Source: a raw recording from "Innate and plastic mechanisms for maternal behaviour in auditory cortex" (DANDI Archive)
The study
The authors image calcium in excitatory or inhibitory neurons of the auditory cortex of female mice while playing pure tones, pup distress calls, or calls made faster or slower. They ask how much of the cortex's sensitivity to pup calls is innate and how experience with pups and oxytocin shape it.

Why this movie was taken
NV32, a virgin female co-housed with a mother and litter, was tested for retrieval every 12 h and imaged at stages from the naive baseline onward; this recording is from 24 h after she first retrieved pups. Two-photon imaging in vivo of a calcium indicator (type not recorded) in excitatory neurons; a cell brightens as calcium rises with firing. Prototypical calls (with the most common interval between syllables) and non-prototypical calls were played; the session label suggests one prototype (j8a) and two non-prototypes (j1a, j3a). Sound times are not stored, so no change can be tied to a call. One grey panel, about 3.9 frames per second, 59 s excerpt (raw frames 276-509 of 1220); 3-frame running mean (0.8 s), slight smoothing, fixed contrast, no motion or bleaching correction. Scale not recorded; the picture may be rotated or mirrored.

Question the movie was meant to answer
Do excitatory neurons respond to prototypical and non-prototypical pup calls at this stage of co-housing, and which ones?

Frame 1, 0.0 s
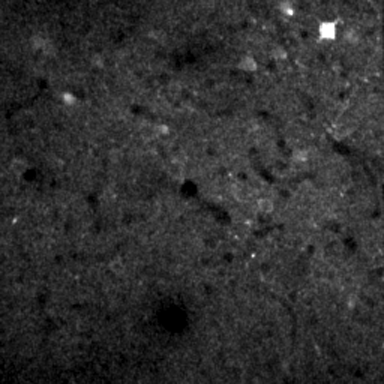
Excitatory neurons of the auditory cortex are seen here through a calcium indicator. When a cell fires, voltage-gated channels admit calcium, the indicator brightens within a fraction of a second, and it fades over about a second or more as pumps and buffers clear the ion. Axons and dendrites, too fine to separate, make the diffuse neuropil glow between somata. Blood vessels carry no indicator, so they appear as dark discs where they run through the plane and dark streaks where they lie along it; some smaller gaps may be unlabelled cells.

The experiment asks whether these neurons fire to pup calls with typical or altered syllable timing, one day after this virgin first retrieved pups. In other work, auditory cortical responses to sound are often sparse, so most cells may stay quiet.

At this moment most somata barely rise above the neuropil, which fits low firing, though weak expression would look the same. A few stand out, including the two in the close-up, and one soma with short processes is saturated. That cell could be very active, but it may simply be overfilled with indicator, as unhealthy cells often are. A single frame cannot separate baseline from firing; only a rise and decay will.

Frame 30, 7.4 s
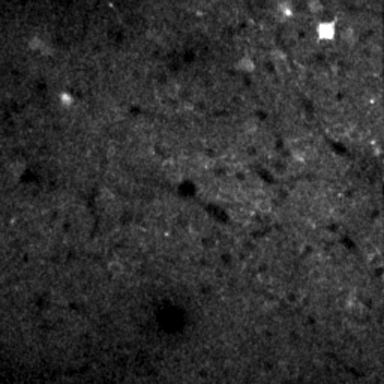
A few excitatory neurons fire in this interval, at different times, while most stay quiet. By 2.6 s two separate somata have brightened together: the right-hand cell of the earlier pair, already dimming from an earlier elevation at 0 s, and a neighbour that had barely shown. The first loses half its signal within about 0.8 s of its peak and the second within about 1.3 s, as expected when a short burst ends and calcium is cleared. Thin neurites elsewhere also light up at 2.6 s and mostly fade by 3.6 s, probably calcium entry in axons or dendrites, though a small focus shift could contribute.

The other cell of the pair behaves differently. It dims until 2.6 s, brightens sharply by 3.6 s and is still bright at 7.4 s, so it probably keeps firing or fires repeatedly.

Joint onset suggests shared input, but a call or spontaneous activity could provide it. The saturated cell dims by about 40% to 4.6 s and is back at its ceiling by about 6 s, while its neighbours and the nearby vessels hold steady. That is more like calcium falling and rising again than an overfilled cell with a fixed signal.

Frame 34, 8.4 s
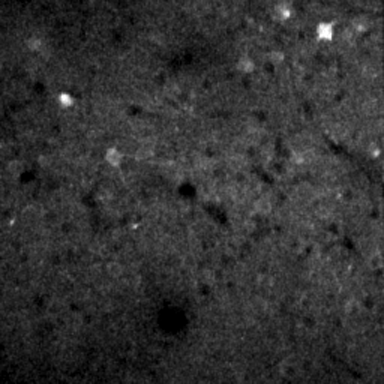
An excitatory neuron with an angular soma fires here. It was at neuropil level until 7.7 s, starts to brighten by 7.9 s, and by 8.4 s shows its soma and thin processes. Calcium entering soma and dendrites within half a second looks like this, and the small round vessel, the central vessels and the dark gaps around the cell keep their outlines through the rise. A fainter soma beside it and another next to the small round vessel become just visible at the same time, so several cells may share an input.

The tissue may also move slightly. Thin vessel streaks vary a little, and small bright neurite spots vanish in some places while others appear. Movement this slight cannot easily bring a whole neuron out of the neuropil without altering the structures around it, although the neurite spots could be either calcium entry or movement.

The remaining cell of the earlier pair, which has stayed bright since 3.6 s, brightens further, probably through more firing. The saturated cell begins to dim slightly.

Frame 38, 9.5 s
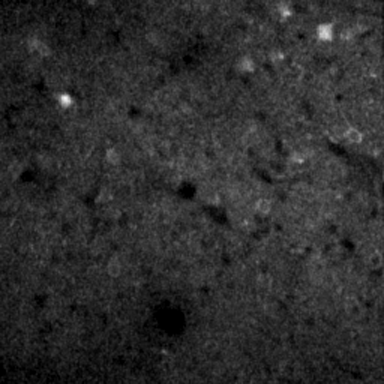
The angular neuron clears its calcium after the brief event at 8.4 s. It starts to fade by about 8.7 s, before the tissue moves, and falls to half its peak in about 1 s; its thin processes disappear first, the horizontal one by 9.0 s and the other by 9.2 s.

The tissue then moves briefly, mostly from 9.0 s, so the end of the interval is less secure. Thin dark vessel streaks vanish or change outline, and the whole field softens. The saturated cell loses its pointed corners during this movement. It had been dimming since about 8 s, so part of its loss may be falling calcium rather than lost focus.

Other excitatory neurons are visible as rings, since the indicator fills the cytoplasm and is largely excluded from the nucleus, as is typical of healthy cells. One, below and beside the central vessels, is clear from 8.7 s. Another, with a thin process beside the long vessel, appears at 9.5 s. It could be starting to fire, but its abrupt appearance during the movement leaves this open; a later decay with steady vessels would support it.

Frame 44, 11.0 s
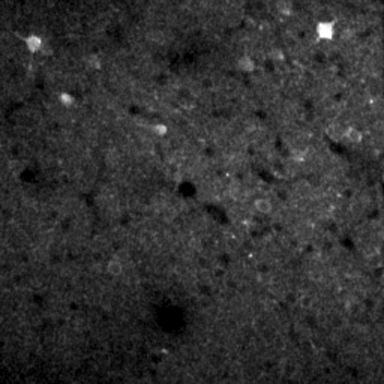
Three excitatory neurons fire in turn. The ring-shaped neuron beside the long vessel brightens first: its cytoplasm and thin process light up together by 9.7 s, peak near 10 s and lose half their signal in about 1 s. The neighbouring vessel keeps much the same outline, and the dark nucleus suggests a healthy cell, so a short burst admitting calcium into soma and dendrite is the best reading. Fading from 10.2 s fits calcium clearance.

The tissue has settled by 10 s. From 10.6 s the round soma in the upper corner opposite the saturated cell, faintly visible since the start, brightens steeply and by 11.0 s shows a horizontal and a descending dendrite. A soma touching it hardly changes, which speaks against a focus shift.

The right-hand cell of the early pair, which fired at 2.6 s, also lights up at 10.8 s, now with a tapering process, and the neighbour that joined it then brightens weakly again. Their second joint rise makes shared input more likely. The angular neuron stays faint although the tissue has settled, so its event at 8.4 s was real firing. Most other somata stay dim.

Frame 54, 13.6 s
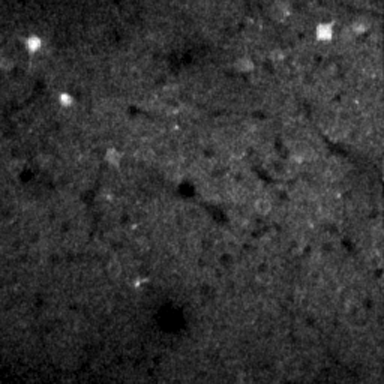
The round neuron in the upper corner reaches its peak at 11.7 s and stays bright to 13.6 s, so it probably fires a sustained train. Its horizontal dendrite dims while the soma holds its signal, as expected if thin dendrites clear calcium faster; in cortical layer 5 neurons, calcium signals rise and decay more slowly in the soma than in dendrites (PMC6974354).

The soma with the tapering process is clearing calcium after its burst. It peaks at 11.2 s and loses half its signal in about 1 s; its process goes first, by 11.8 s, and the soma is almost gone by 12.8 s. The ring-shaped neuron by the long vessel returns to neuropil level too.

The bright round soma below the upper-corner neuron dims to about 12.2 s, then brightens by 13.6 s, probably a new burst. The angular neuron that fired at 8.4 s becomes visible again by 13.3 s, perhaps the start of further firing. The soma beside the small round vessel rises slightly from 12.5 s. A small bright neurite or soma edge shows above the large dark vessel. Slight movement near 13.6 s could add to the latest changes.

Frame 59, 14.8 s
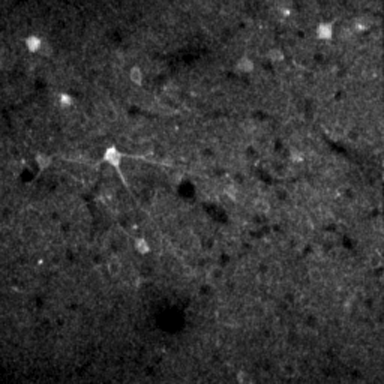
The angular excitatory neuron, which fired briefly at 8.4 s and has been faint since 13.3 s, fires a much stronger burst. Its soma stays dim to 14.3 s, then brightens sharply by 14.6 s and again by 14.8 s, as dendrites light up in several directions. Spikes travelling back into dendrites open calcium channels there, which could explain the joint rise. The soma was already in view and the vessels keep their outlines, which favours firing.

Two other somata, one beside the small round vessel and one below, rise within the same half second. The first also showed weakly when the angular neuron fired at 8.4 s. Shared input could recruit all three. Long fine neurites lighting up between and around them are probably dendrites and axons of the active cells.

A ring-shaped neuron appears at 13.8 s, peaks around 14.3-14.6 s and dims slightly. Slight movement near 13.8 s leaves that one less certain. The bright neurite above the large vessel fades. The round soma below the upper-corner neuron also dims, consistent with clearance, as does the upper-corner neuron itself.

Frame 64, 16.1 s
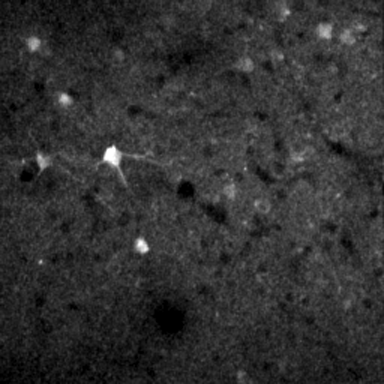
The angular excitatory neuron probably keeps firing through much of this interval, as its soma climbs to the display ceiling by about 15.4 s and stays there to 16.1 s. Its dendrites brighten until about 15.4 s. The soma below brightens sharply by 15.4 s and stays bright, while the one beside the small round vessel rises more slowly. Three somata rising in place over about a second support overlapping activity, perhaps from shared input, though a call cannot be identified as its source.

The dendrites lose most of their signal by 16.1 s while the soma stays bright. The vessels and dark gaps around the cell look the same with and without these dendrites, so faster calcium clearance in thin processes is the better explanation than lost focus; in cortical layer 5 neurons calcium signals decay faster in dendrites than in somata (PMC6974354). Fine neurites across the field fade over the same second, and the upper ring-shaped neuron is lost by 15.4 s.

The saturated cell dims by more than half between 13 and 16 s, while its neighbours stay put, so its calcium is probably falling too.

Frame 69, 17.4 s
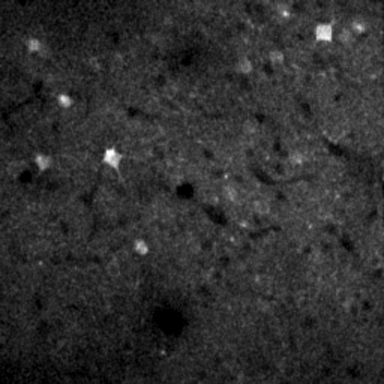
The three excitatory neurons that rose together are no longer rising, and some of their calcium is being cleared as firing eases. The lower soma dims steadily from 16.1 to 17.4 s, and the one beside the small round vessel dims slightly. The angular soma stays near the display ceiling until about 17.2 s and then loses a little signal, so residual calcium or continued spiking could be holding it up. Its horizontal dendrite is nearly gone by 16.9 s and its lower one shortens, continuing the faster clearance of the thin processes. The vessels and gaps around these cells stay much as they were, which makes defocus a weaker explanation.

The saturated cell brightens and regains its corners and processes from about 16.6 s, after falling since 13 s. The soma just beside it, the triangular soma below and the small dark gap next to it do not change in step. A fresh burst filling soma and processes with calcium is therefore more likely than a return to focus. The two cells that rose together at 2.6 s show a weak joint rise near 17 s.

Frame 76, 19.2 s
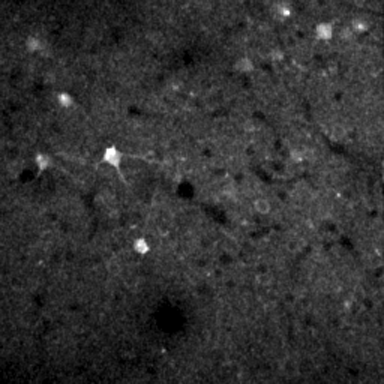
The three neurons that fired together around 14.5 s fire together again. The lower soma falls to about a third of its earlier peak by 18.4 s and the angular soma dims more slightly; then both brighten, most of the rise coming between 18.7 and 19.2 s, as the angular cell's horizontal and lower dendrites reappear. The soma beside the small round vessel, which shows a short process from 17.9 s, rises again too. A fresh burst fills soma and dendrites with calcium like this. The vessels and dark gaps around these cells match those seen when the dendrites were absent, so movement in depth does not explain their return.

This second joint rise supports overlapping activity, most strongly for the angular and lower cells; the third had stayed high in between. Shared input is plausible, but connections between them or a common brain state would look the same.

The saturated cell dims between 17.3 and 19.2 s and loses its corners, out of step with the three. Its calcium is probably falling again, since nothing beside it is lost at the same time. A ring-shaped soma beyond the central vessels sharpens slightly.

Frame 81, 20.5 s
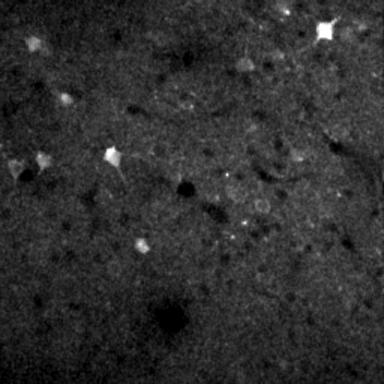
The second joint burst passes its peak, and two further neurons become active. The angular neuron's soma and dendrites brighten to 19.5-19.7 s, revealing a forked horizontal branch, then that branch fades almost completely by 20.5 s while the soma stays bright. This repeats the sequence seen after 15.4 s: thin dendrites clear their calcium within about a second and the soma lags. The lower soma begins to dim by 20.5 s, as expected when its burst ends.

Across the small round vessel from its bright neighbour, a triangular soma with a darker centre appears at 20.0 s and stays to 20.5 s. Calcium entering a healthy neuron during a burst would fill its cytoplasm this way, and the vessel between the two cells keeps its outline, which favours firing over movement into focus.

The saturated cell doubles its signal between 19.4 and 20.2 s and regains its corners and processes, while the tissue around it is unchanged. It probably fires too, about half a second after the others rather than with them, so it may follow a different input.

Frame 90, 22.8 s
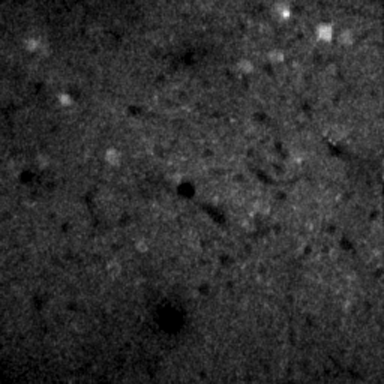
The angular excitatory neuron and the soma below it are clearing calcium after their firing stops. Both fade progressively over more than 2 s, losing half their signal in about 1.5 and 1.3 s, the slow decline expected as pumps and buffers remove calcium. The soma beside the small round vessel falls almost to the neuropil level, and its triangular neighbour is already faint by 21.0 s, which fits a brief burst.

Lost focus explains this poorly: the vessels and gaps around these cells keep their outlines to about 22 s while the somata fall. The common decline fits the end of activity that has overlapped since 14.5 s, though its trigger is unknown.

From about 22.2 s the tissue moves briefly. The ring-shaped soma beyond the central vessels is lost, two somata emerge near the saturated cell, and another ring peaks below the lower soma, so these changes cannot be read as firing. The saturated cell, bright to about 21.5 s, dims across the same time and part of that loss may be movement. The lower soma itself now shows a darker nucleus, typical of a healthy cell.

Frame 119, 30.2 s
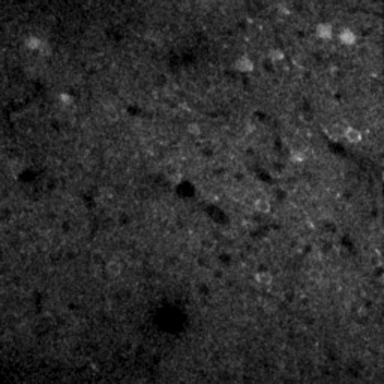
Three more excitatory neurons fire here, each at its own time, while the angular neuron finishes clearing its calcium. That neuron fades to neuropil level by 25.3 s and, like the soma below it, stays dark.

Just above the angular neuron, beside a thin vessel, a soma and its processes brighten from about 24.2 s, peak at 25.0-25.3 s and are nearly lost by 26.6 s, with the vessel unchanged: a brief burst.

The saturated cell's neighbour fires twice. It brightens about 2.5-fold by 26.0 s, is back near baseline within about 1 s, then brightens more strongly, with processes, by 28.9 s. A ring-shaped neuron by the long vessel, probably the cell that fired at 9.7 s, lights up with its dendrite by 27.6 s, dims, then partly recovers. A second ring beside it by 30.2 s suggests slight movement there.

The saturated cell itself declines smoothly from 25 s to less than a third of its signal by 30.2 s. Its firing neighbour, the triangular soma and the dark gap next to it stay in view unchanged in shape, so calcium clearance with little firing fits better than lost focus. An overfilled cell should not dim like this.

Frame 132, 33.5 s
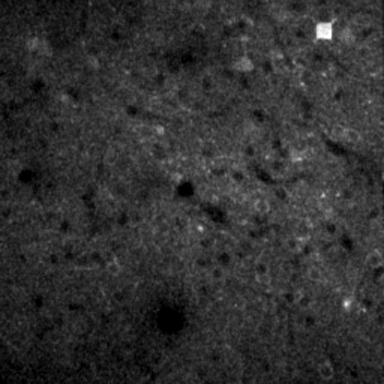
The saturated cell's neighbour and the ring-shaped neuron by the long vessel are clearing calcium after firing, while the saturated cell starts to fire again. The neighbour falls towards its resting level over 3 s. The saturated cell reaches its lowest signal so far at about 31.4 s, then rises about fivefold by 33.5 s and regains its corners and a process. The somata and dark gap beside it look the same before and after, so renewed calcium entry explains this better than refocusing.

The ring-shaped neuron blurs by 31.7 s and sharpens at 32.5 s, so its calcium probably stayed raised through a brief focus change; its partial recovery before 30.2 s may likewise have been refocusing rather than renewed firing. By 33.5 s both rings are still traceable but much fainter, which favours real clearance.

The soma with the tapering process, which fired at 2.6 and 11 s, and its usual partner rise weakly together near 33.3 s. Two small bright structures, one low in the field and one below the central vessels, stand out by 33.5 s. Calcium in a neurite or the edge of a soma is possible, but other rings and neurites appear too, so movement into focus is at least as likely.

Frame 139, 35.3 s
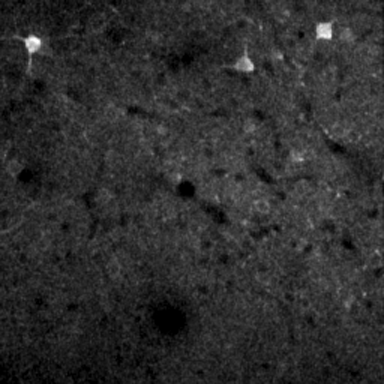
Two excitatory neurons, well apart, begin firing within the same half second. Both somata are already faintly in view until 34.3 s. The round one in the upper corner opposite the saturated cell, which fired strongly around 11 s, brightens by 34.8 s, then keeps climbing to 35.3 s as its horizontal and descending dendrites fill in. The faint soma touching it hardly changes. Continued calcium entry during a burst explains that selective rise.

The triangular soma nearer the saturated cell gains an ascending process and doubles its signal by 34.8-35.2 s. It had held an almost constant brightness until now, through every earlier movement of the tissue, and the somata next to it do not change, so it is probably firing too. Joint onset could reflect common input; a single coincidence cannot show it. The vessels stay nearly constant, although some thin streaks lengthen between 34.3 and 34.8 s.

The small bright structures from 33.5 s fade, the central one by 34.3 s and the lower one soon after, leaving clearance or defocus possible. The saturated cell dims, then starts to recover.

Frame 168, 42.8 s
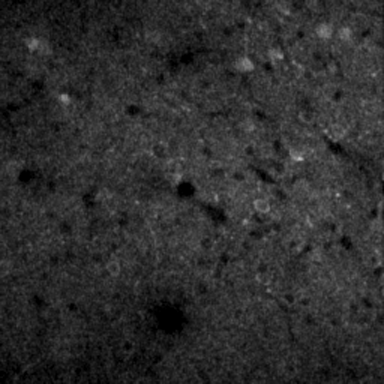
The round excitatory neuron in the upper corner is clearing calcium after its burst, dimming steadily from 36.6 s. The triangular soma is back near its resting level within about 2 s, so its burst was brief.

The soma with the tapering process, which fired at 2.6 and 11 s, fires again: faint at 35.3 s, bright at 36.6 s, lost by 37.9 s. This time its usual partner hardly brightens. The round soma below the upper-corner neuron has faded to near neuropil level by 38.5 s, then rises from 38.9 s, is bright by 40.2-41.5 s and dimmer at 42.8 s, probably a slower or repeated event.

Scattered neurites stand out at 38.9 s and are mostly gone by 40.2 s. The vessels stay the same across the field, so calcium entry in dendrites or axons is likely, although their parent cells are not visible.

The saturated cell brightens briefly at 36.2 s and 38.5 s, then falls smoothly to a fraction of its peak by 42.8 s, leaving a dim rounded soma. Its neighbour and the triangular soma stay visible at constant brightness, so it is clearing calcium rather than leaving focus, which argues strongly against a fixed overfilled signal.

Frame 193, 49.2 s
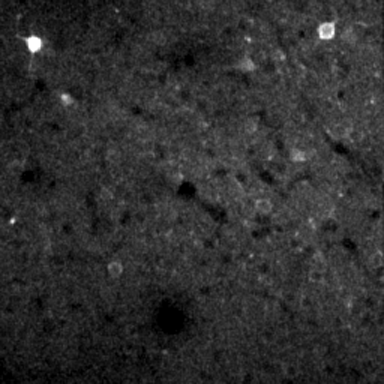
Several known neurons fire again. The angular neuron brightens with its dendrites from 43.3 s, and the soma beside the small round vessel, its partner around 14.5 and 19 s, follows within about half a second. Both lose half their signal within about a second, a weaker repeat of their joint activity, in which the lower soma barely takes part. A brief tissue movement at about 45 s comes after their peaks.

The round neuron in the upper corner fires its third and strongest burst. Its soma is faint to 46.1 s, bright with several dendrites by 47.1 s, and at the display ceiling from 48.1 to 49.2 s. The soma below it brightens by the same 47.1 s and is fading by 49.2 s. Shared input could drive both, but each has also risen without the other.

The saturated cell, almost lost in the neuropil from 44 to 48 s, lights up as a ring by 48.7 s and fills in by 49.2 s. Its neighbours stay in view throughout, so this is a real burst, although slight movement accompanies it. Indicator is often excluded from the nucleus in healthy neurons and enters it in overloaded ones (PMC9699699), so this ring points to an active cell rather than an overfilled one.

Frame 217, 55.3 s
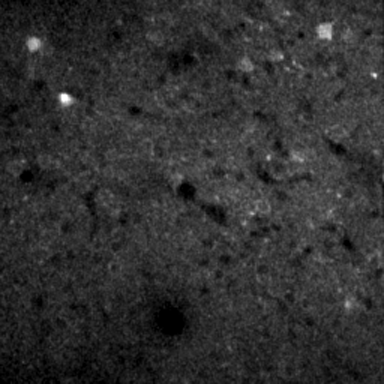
The two excitatory neurons in the upper corner both still hold raised calcium, on different schedules. The round one dims at 51.2 s, regains its brightness and descending dendrite at 52.2 s, then fades steadily to 55.3 s, with that dendrite barely traceable. The late decline fits calcium clearance after its third burst; the brief dip and recovery could be renewed firing or refocusing, since the tissue shifts slightly at 51 s. The soma below brightens by 50.2-51.2 s, eases to about 54 s, then brightens again by 55.3 s, so it rises while its neighbour falls. The nearby vessels keep their outlines across these changes, so separate firing explains the pattern better than a difference in depth.

The saturated cell stays bright to about 54 s and has dimmed by about half at 55.3 s, again with neighbours unchanged.

The tissue sits slightly displaced from about 51 to 54 s. A compact bright structure near the far edge appears around then and weakens by 55.3 s, while the lower ring is lost by 51.2 s; firing and focus remain inseparable there. Most other somata stay near neuropil level, as expected for sparse activity.

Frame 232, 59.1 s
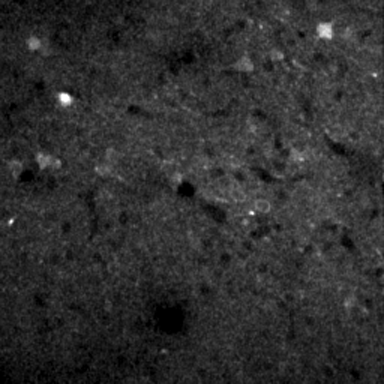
The excitatory neuron beside the small round vessel, active with the angular neuron around 14.5, 19 and 44 s, fires its strongest burst so far. Its soma is faint at 55.3 s, brightens with long branching dendrites by 56.6 s, and remains well above neuropil level to 59.1 s. The dendrites vanish by 57.3 s while the soma stays bright and the vessels hold their shape, which fits faster calcium clearance in thin processes. The triangular soma across the vessel, which also rose after its neighbour at 20 s, brightens within the same second, so the two may share input. The angular neuron stays quiet at first, then shows a weak rise at 57.9-58.4 s, with processes of unclear origin beside it; this partnership is not fixed.

The saturated cell climbs back to its ceiling by 57 s and falls again by 59.1 s. The ring beside the central vessels sharpens and nearby bright spots appear, through activity or slight movement.

In the upper corner, the round neuron keeps fading, consistent with clearance after its last burst. The soma below stays bright, which supports sustained calcium elevation. Activity thus looks sparse and staggered, but without sound times none of it can be assigned to a call.

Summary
Excitatory auditory cortical neurons admit calcium when they fire, and the indicator reports this as a fast brightening and slower fading, here with half lost in about 1 s after brief bursts. Activity looked sparse and staggered. An angular neuron fired briefly at 8.4 s, then gave one of the strongest events: it rose from about 14.3 s, fired again at about 19 s and had cleared to neuropil level by 25.3 s. A soma below it and one beside the small round vessel rose with it both times. The angular and vessel-side cells rose together again, weakly, near 44 s.

The round upper-corner neuron fired from about 10.8, 34.8 and 46.7 s, and the soma below it on its own schedule. A triangular soma fired with the upper-corner neuron at 35 s. Smaller bursts occurred at 24-30 s in separate cells, and the vessel-side neuron fired strongly at 56.6 s. Dendrites lit up with their somata and faded sooner. The tissue moved briefly near 9.5, 22.7 and 45 s and was slightly displaced from 48 to 54 s, but vessels otherwise held their outlines, so most large events were calcium changes. Most somata stayed near neuropil level.

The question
This movie answers the question only in small part. It identifies a few excitatory neurons that were active 24 h after first retrieval: the angular neuron, the soma below it, the vessel-side neuron, the two upper-corner neurons, the triangular soma, the saturated cell and its neighbour, the ring by the long vessel, and the pair that rose at 2.6 s. Whether any of them responded to prototypical or non-prototypical calls cannot be answered, because sound times are missing and spontaneous firing would look the same. Joint onsets show coordination, not a call. Quiet cells cannot be called unresponsive from 59 s. One stage also cannot show an effect of co-housing.

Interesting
1. Separated neurons repeatedly rose together: the angular, lower and vessel-side cells at about 14.5 and 19 s, and another pair at 2.6 and 11 s. They could share input or belong to one ensemble. I am fairly confident of the coincidences, less so of their cause, because membership varied: the pair's main cell fired almost alone at 36.5 s. Sound-aligned repeated trials would test whether calls recruit the same groups.

2. The two upper-corner neurons are close, yet active in different combinations: both are bright at 13.6 s, only the upper at 35.3 s, mainly the lower at 59.1 s. Neighbours may have different tuning or inputs. Confidence is fairly good, because nearby vessels looked the same each time. Responses of both to tones and calls would test this.

3. The saturated cell was not constant. It fell almost to neuropil level by 44-48 s, then lit up as a ring at 48.7 s, with its neighbours unchanged. It is probably a very active neuron with strong expression, rather than an overfilled, unresponsive one. Its display ceiling hides its true peaks. Targeted spike recording would show whether it fires tonically or in long trains.

